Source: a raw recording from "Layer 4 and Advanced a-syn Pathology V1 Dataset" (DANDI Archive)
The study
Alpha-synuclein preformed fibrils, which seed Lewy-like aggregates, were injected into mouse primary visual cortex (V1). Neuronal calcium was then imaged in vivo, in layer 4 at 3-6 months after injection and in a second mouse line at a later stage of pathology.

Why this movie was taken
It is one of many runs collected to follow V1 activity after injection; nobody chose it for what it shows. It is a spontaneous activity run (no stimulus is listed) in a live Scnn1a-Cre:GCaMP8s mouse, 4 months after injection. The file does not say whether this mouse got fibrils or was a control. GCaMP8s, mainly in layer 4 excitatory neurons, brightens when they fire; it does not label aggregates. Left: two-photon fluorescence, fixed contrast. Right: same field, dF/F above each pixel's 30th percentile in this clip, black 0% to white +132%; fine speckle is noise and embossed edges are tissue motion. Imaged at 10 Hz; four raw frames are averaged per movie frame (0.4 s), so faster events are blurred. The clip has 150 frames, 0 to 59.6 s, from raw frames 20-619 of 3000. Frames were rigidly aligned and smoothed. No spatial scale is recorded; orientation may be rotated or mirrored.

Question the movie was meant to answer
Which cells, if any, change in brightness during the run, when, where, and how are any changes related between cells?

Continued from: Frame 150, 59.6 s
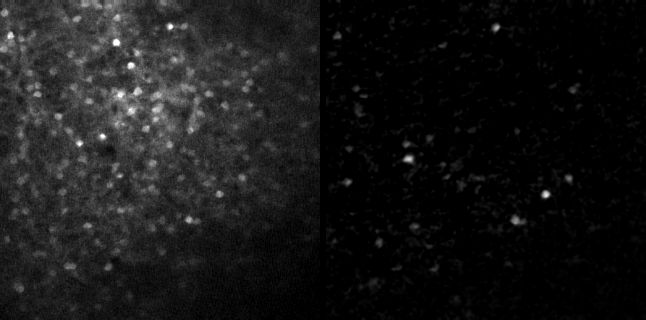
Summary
Layer 4 excitatory neurons receive thalamic input, excite one another and are restrained by mostly unlabelled interneurons. Their spikes admit calcium, which GCaMP8s reports. Throughout this minute, small, changing sets of neurons fired while most stayed quiet. About 20 cells at a time stood more than 40% above their own baseline until 28 s, but only about 9 after 33 s. One soma in the lateral cluster stayed active from 0 s to about 29 s, with a pause near 25 s, probably by repeated firing. Separated neurons rose together most clearly near 2.4, 7.2, 9.2-9.6, 11.2 and 26.0 s, more weakly near 4.8 and 32 s, which suggests some shared thalamic, arousal-related or local drive. A central trio was recruited over several seconds (about 20-24 s), followed by a lower group (26-28.4 s). Later recruitment was staggered: scattered cells at 35.6-37.6 s, around the vessel (42-44.4 s), the upper lateral field (48-49 s) and a lower group (52-59 s). One neuron beside the vessel burst at 59.6 s. No population-wide burst or travelling wave appeared.

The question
The movie answers this partly. Which neurons changed, where and when is clear for strong responders: compare the different active sets at 0.0, 10.8, 18.4, 41.2 and 59.6 s. Weak responders are uncertain because of noise, motion and field-wide brightness changes, and onsets are known only to about 0.4 s. Relations between cells are less clear. Some separated neurons rose together (7.2, 9.2, 11.2, 26.0 s), but these groupings only slightly exceed what independent timing would give. Local groups were recruited over seconds (20-28 s), and neighbours often diverged (18.4, 59.6 s). This favours loosely shared input plus individual timing, but cannot separate common drive, recurrent excitation and chance. The diffuse rises and falls are weak evidence for shared drive, because silent somata change with them (33.6, 39.2 s). Treatment is unknown, so nothing here can be attributed to alpha-synuclein.

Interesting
1. Close neighbours fire separately. In the upper-margin pair, one soma dominates at 10.8 and 18.4 s, its partner at 59.6 s. They may receive different inputs despite proximity. I am fairly sure of the divergence, not its cause. Neuropil-corrected traces from all 3000 frames and visual tuning maps would test this.

2. The lateral-cluster soma was active for almost 30 s, dipped at 25.2 s, resumed by 26.0 s together with other lateral cells, then fell silent. This could be normal state-dependent firing or unusual excitability. Sustained calcium is likely; continuous spiking is inferred. Targeted electrophysiology, and comparison of fibril and control mice with aggregates stained afterwards, would help.

3. Fewer neurons are active late than early, and the whole field also dims, most deeply at 39.2-40.0 s, when silent somata lose about a sixth of their brightness. The same somata remain recognisable, and another spontaneous clip from this mouse shows no such decline in active cells, so simple bleaching is an unlikely full explanation for the fewer active cells. Arousal may have fallen, or blood flow or depth may have shifted: in mouse V1 even calcium-insensitive GFP changes with blood flow (PMC12119086). Confidence in the cause is low. Pupil and running records, a calcium-insensitive reference label and the full run would separate these.

